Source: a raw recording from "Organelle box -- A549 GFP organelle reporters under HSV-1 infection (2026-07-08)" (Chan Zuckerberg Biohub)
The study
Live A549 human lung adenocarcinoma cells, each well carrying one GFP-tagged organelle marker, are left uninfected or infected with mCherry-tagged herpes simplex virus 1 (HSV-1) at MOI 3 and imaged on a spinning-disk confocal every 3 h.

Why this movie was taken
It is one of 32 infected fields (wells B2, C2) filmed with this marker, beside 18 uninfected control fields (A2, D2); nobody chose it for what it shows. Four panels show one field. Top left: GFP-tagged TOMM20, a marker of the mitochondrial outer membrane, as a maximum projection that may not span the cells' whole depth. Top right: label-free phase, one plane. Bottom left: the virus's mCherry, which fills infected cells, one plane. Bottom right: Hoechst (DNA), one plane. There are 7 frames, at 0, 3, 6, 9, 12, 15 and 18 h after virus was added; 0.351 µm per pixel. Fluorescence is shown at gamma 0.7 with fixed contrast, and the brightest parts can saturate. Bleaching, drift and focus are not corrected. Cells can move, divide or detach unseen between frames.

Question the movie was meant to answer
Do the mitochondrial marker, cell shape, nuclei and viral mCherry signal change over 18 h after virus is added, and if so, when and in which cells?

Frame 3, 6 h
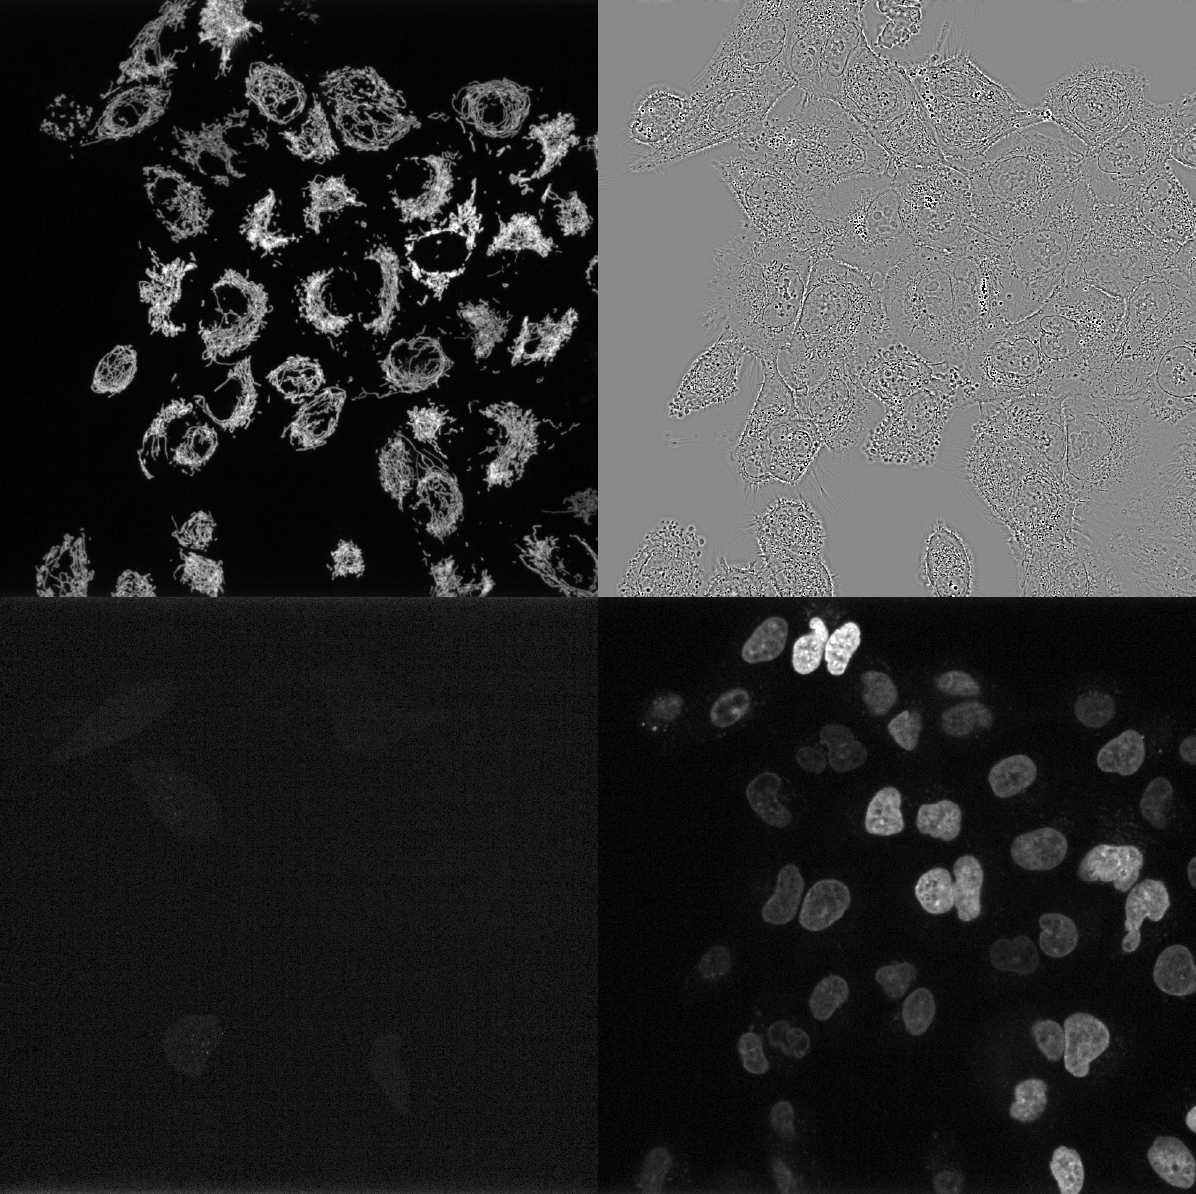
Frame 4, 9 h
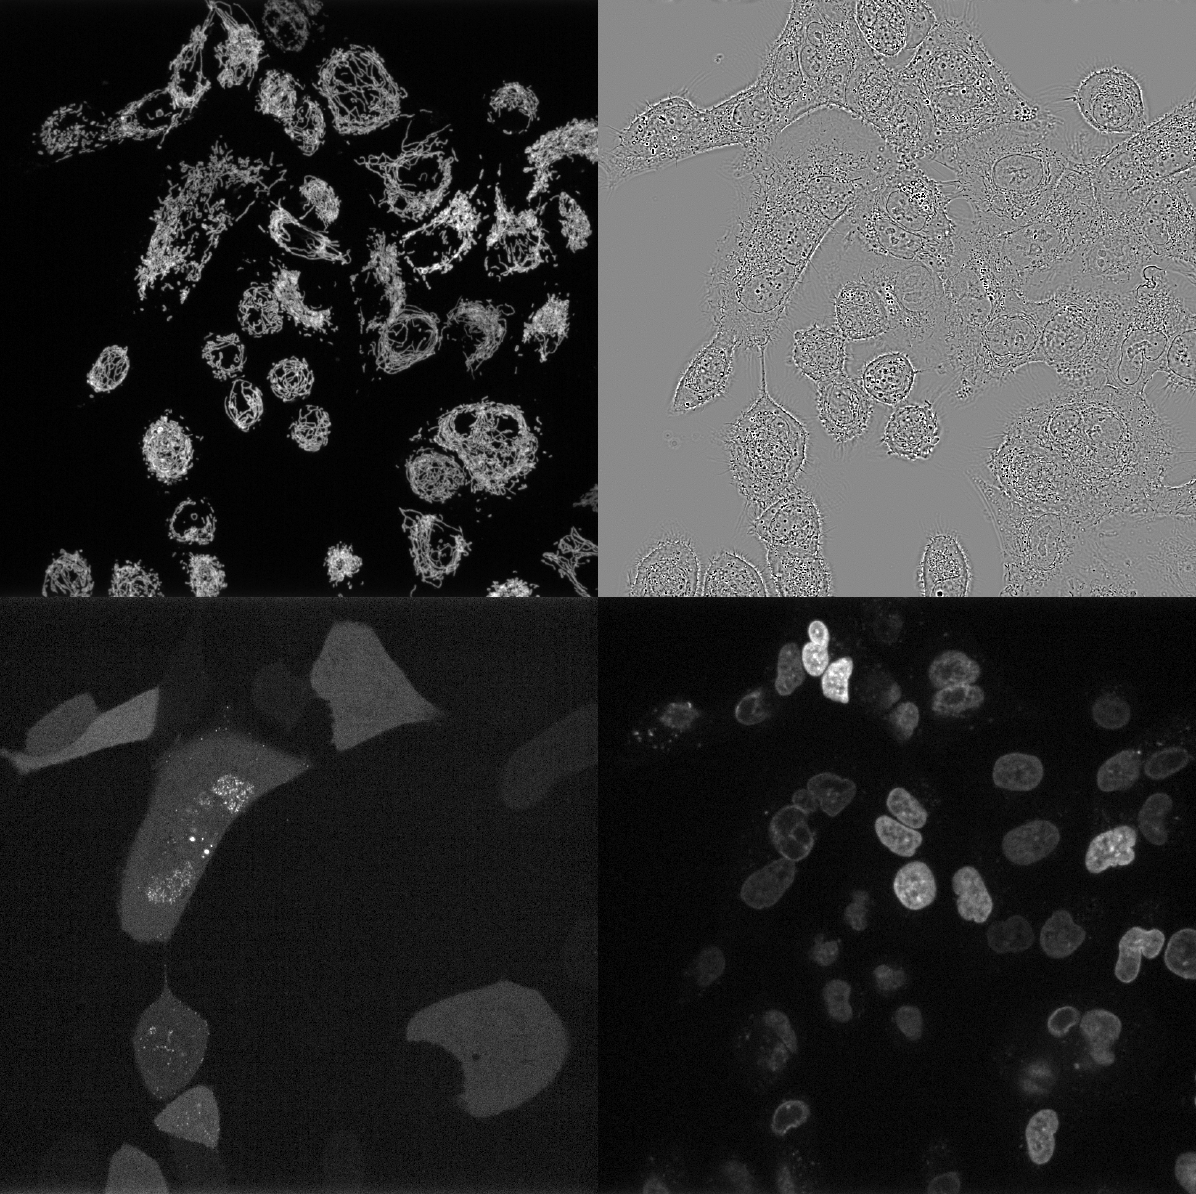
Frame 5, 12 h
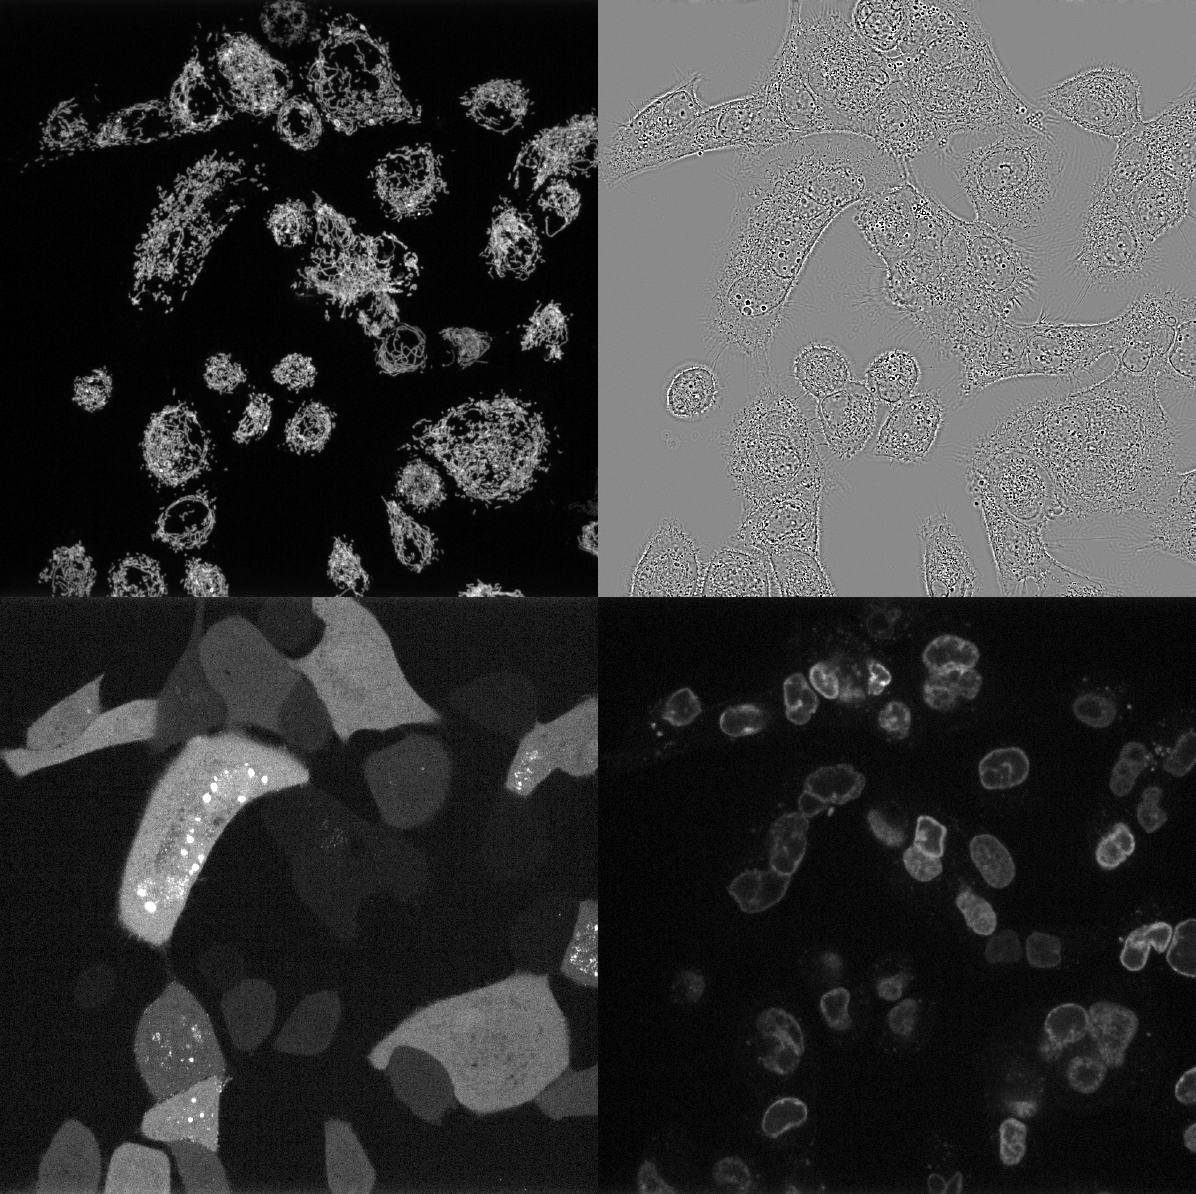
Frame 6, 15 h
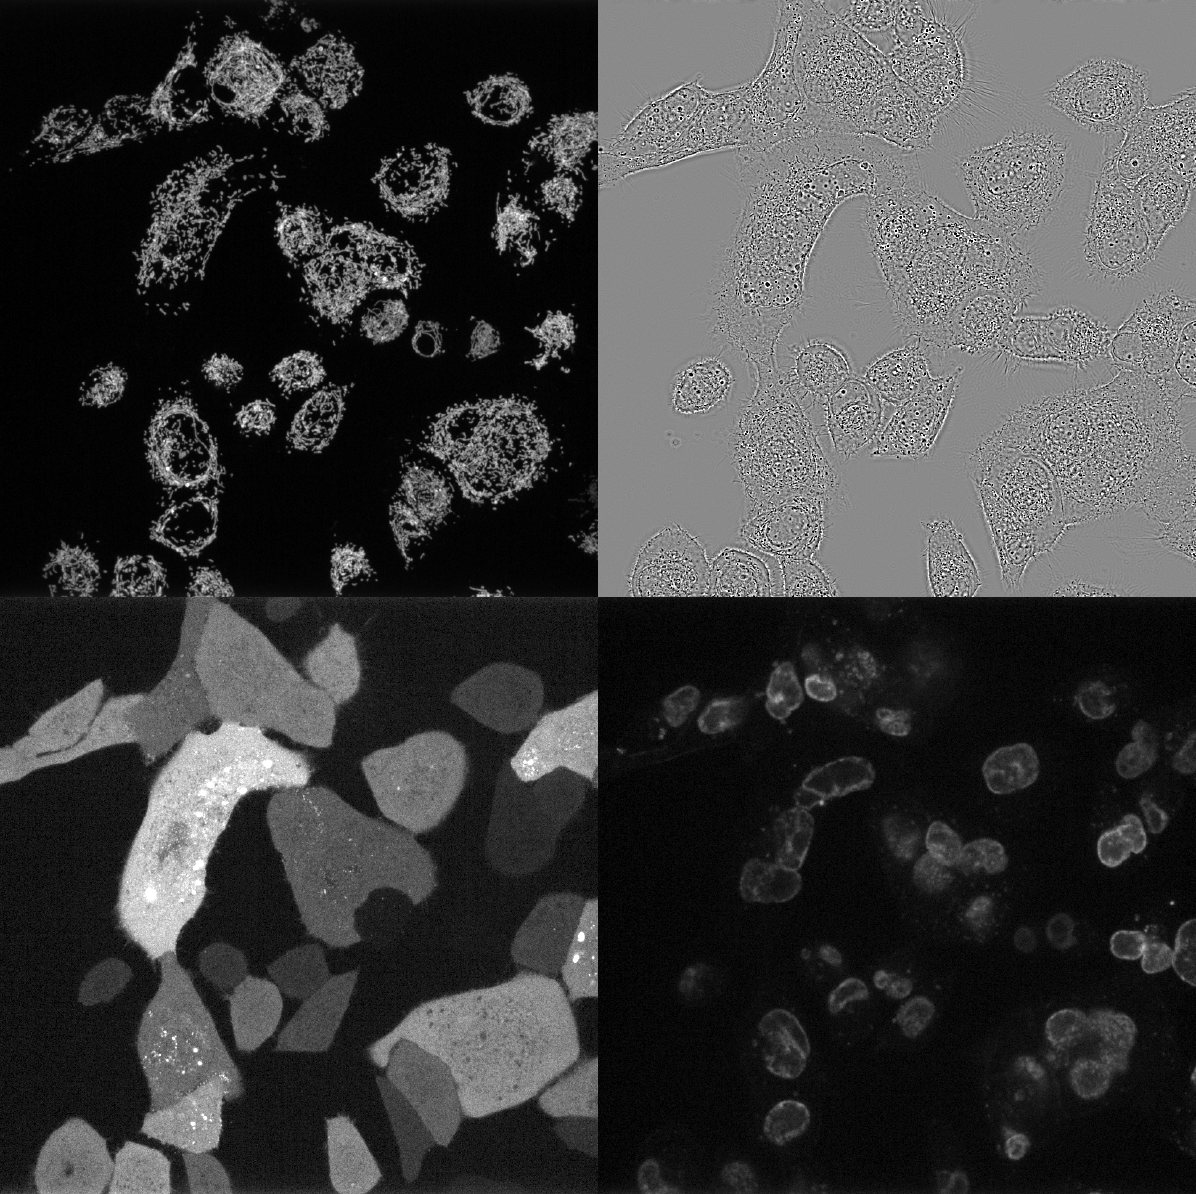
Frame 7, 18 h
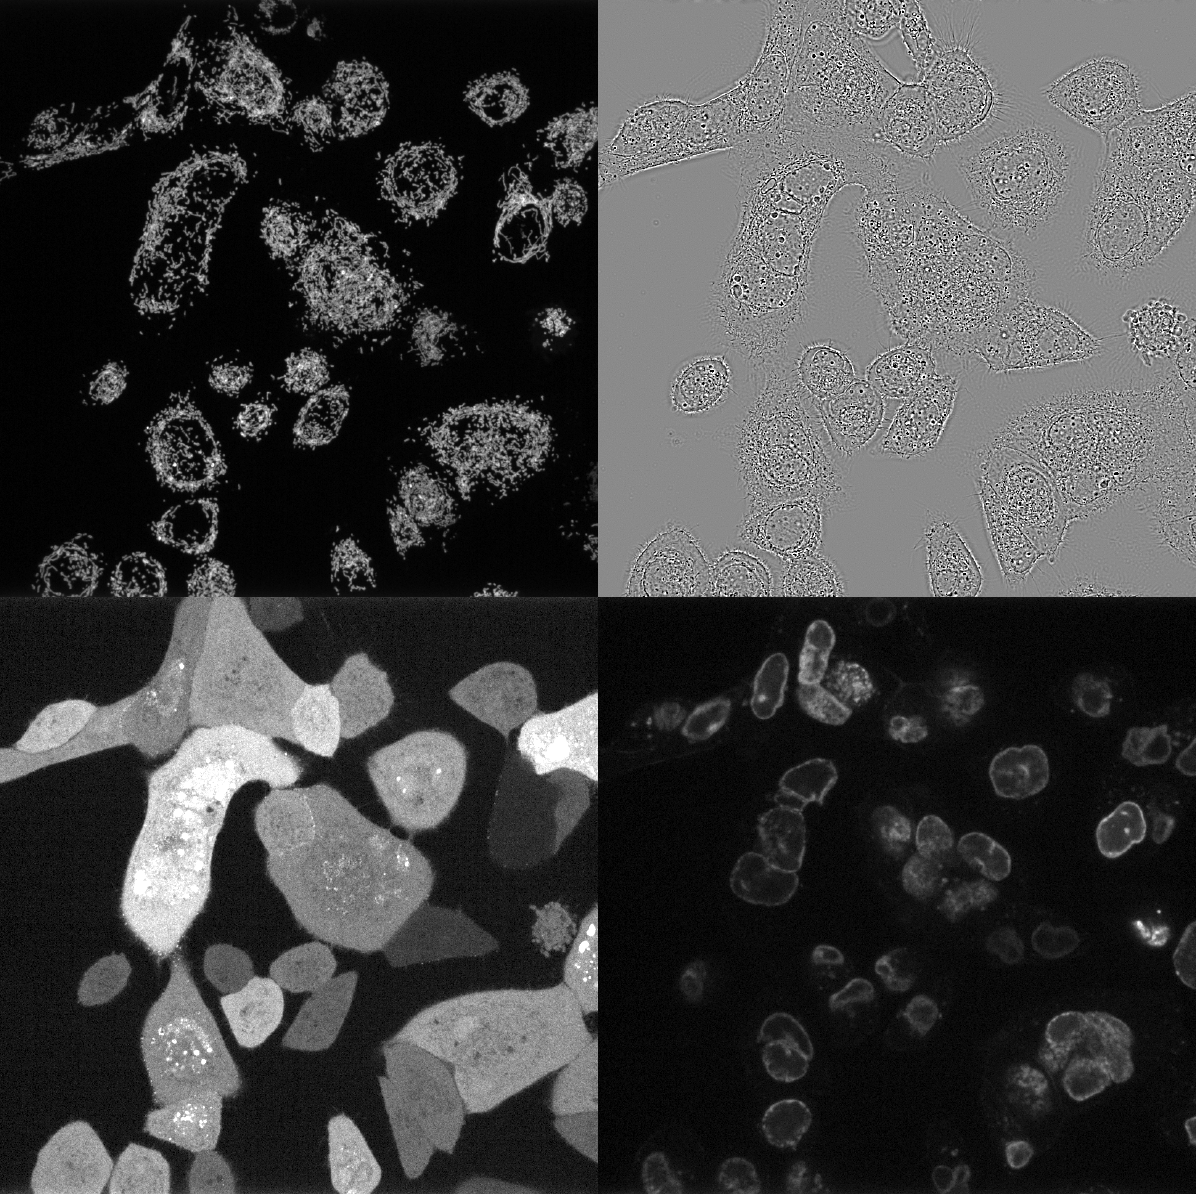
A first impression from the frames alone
Closed ring of mCherry puncta around one unfused or enclosed cell inside a fused body. At 15 h an arc of mCherry puncta sets off one nucleus with its own mitochondrial cluster. By 18 h the puncta form a nearly closed outline around that cell, while the rest of the body shares even mCherry. The mCherry level inside and outside the ring is now similar, so the border shows only because of the puncta. From other work, HSV-1 glycoproteins gE/gI direct virions to cell junctions, so the puncta may be virus or viral protein collected at a membrane that has not fused. Other possibilities are an engulfed cell (entosis-like), remnants of a membrane that is fusing, or reporter in folded membrane. An outline of puncta this complete is not seen around other touching cells in the field.

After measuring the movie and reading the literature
Virus specks line one border beside merged cells
Beside a cluster of merged herpes-infected cells, one neighbour probably stayed separate, and bright specks of the virus's red label line the border where they touch, which fits the known habit of this virus of collecting at cell contacts.

Whether the border is a membrane, whether cytoplasm is shared, and whether the puncta are virus could not be tested: that needs a membrane dye, z-stack, photobleaching and a virion stain. When HSV-1 fuses cells, cytoplasm mixes and a soluble reporter should even out. The first reader saw a closed ring of mCherry puncta around one cell in the central fused body, with the same mCherry level on both sides.

The puncta are real. At 15 h about eight spots of 4.4-11 SD lie on one curve, and at 18 h a longer, fainter line lies on the same side of the same cell. Copies of the curve elsewhere in that body match it in 1% of 200 or fewer, and GFP has no peak there.

The line is not a closed ring. It follows the contact with the fused body, while most of the remaining outline is the cell's free edge, which argues against engulfment.

It is not unique either. Of nine other contacts measured in four infected movies, one, a pair at the lower left of this movie, had a similar spot density at 15 h (3.9 per 10 µm against 6.0 and 4.0 here), and it was gone by 18 h; one in B_2_10 was weaker.

Whether the cell is unfused rests mainly on mCherry. Its local level was 0.75 of its surroundings at 12 h, beyond all 300 comparison discs, then 1.02 at 15 h and 1.15 at 18 h. Two pools rising at different rates fit this. But the 15 h value is inside the null, the 18 h value is below the null's maximum, the step across the line is not significant, and another syncytium varies 1.4-fold within itself. My first, hand-placed estimate of 1.30 was too high. A sharp border at 18 h and a separate nucleus and mitochondrial cluster add support.

Raw-data handling: mCherry is one plane, so overlap in depth could make or hide a border; the GFP projection can superimpose mitochondria, but no averaging was applied to the mCherry. Gamma and 8-bit display make the faint 12 h values coarse. None of these would draw a row of spots that moves with the cell.

The best reading is an infected neighbour, probably unfused, with possible viral material at the contact. HSV-1 accumulation along cell contacts is already shown by time-lapse (PMC10883806), which finds gE, gI and US9 dispensable in non-neuronal cells. What remains is one example at the edge of a fused body.

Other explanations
(a) Remnants of a wall in the act of fusing, about 15%. For: near-equal mCherry at 15 h, punctate line. Against: the levels part again at 18 h and the line is longer then. (b) A cell overlapping in depth, or folded edge, about 15% as at least part of the picture. For: one plane; nucleus blurred at 15 h. Against: discrete spots; mitochondria keep separate territories in the projection. (c) Entosis-like engulfment, about 3%. Against: a free outer edge at both times. (d) Reporter in membrane folds or endosomes, not virus, about 25-30% for what the puncta are. Not excluded. (e) Noise, hot pixels or GFP bleed-through, under 2%. Against: spots of 4-11 SD in line in two frames, moving with the cell, no GFP peak. Items a-c concern geometry and d the puncta, and overlap.

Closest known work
PMC10883806 (Bergeman et al. 2024; opened at passages), the nearest. Same: time-lapse of HSV-1 with red-labelled capsids, puncta building over hours into clusters along cell-cell contacts. Differs: Vero cells, defined virion label, 60 s intervals; no border between a fused body and an unfused cell in the passages read. gE, gI and US9 not required in non-neuronal cells. What is left as new: one such line at the edge of a fused body in A549 cells.
PMC8704881 (review; opened at passages): gE/gI promote delivery to junctions, citing Johnson 2001 and Farnsworth 2006, not opened.
PMC9241892 (opened at passages): superinfecting virions held at the boundary of infected cells; a possible other source of edge puncta, but with added secondary virus.
PMC10675736 (US7/UL56 and syncytium formation; abstract only).

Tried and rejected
Closed ring: rejected. Uniqueness of the line: rejected, 1 of 9 other contacts is similar. 30% brighter at 18 h: narrowed to 15% locally after rerunning with distance bands and null discs. Step across the arc: not significant. The body masks at 15 and 18 h leaked into neighbouring cells, so their nulls and the farthest bands include other cells' borders; the 12 h mask (14,178 px) is smaller and its null tight. Fixed-threshold spot counts: used for controls only, since shot noise rises with brightness. Path measure: misses faint rows at brightness steps. GFP bleed-through: no peak. Nested round cell in C_2_9: dark slit, 0.3 spots per 10 µm, not a repeat.

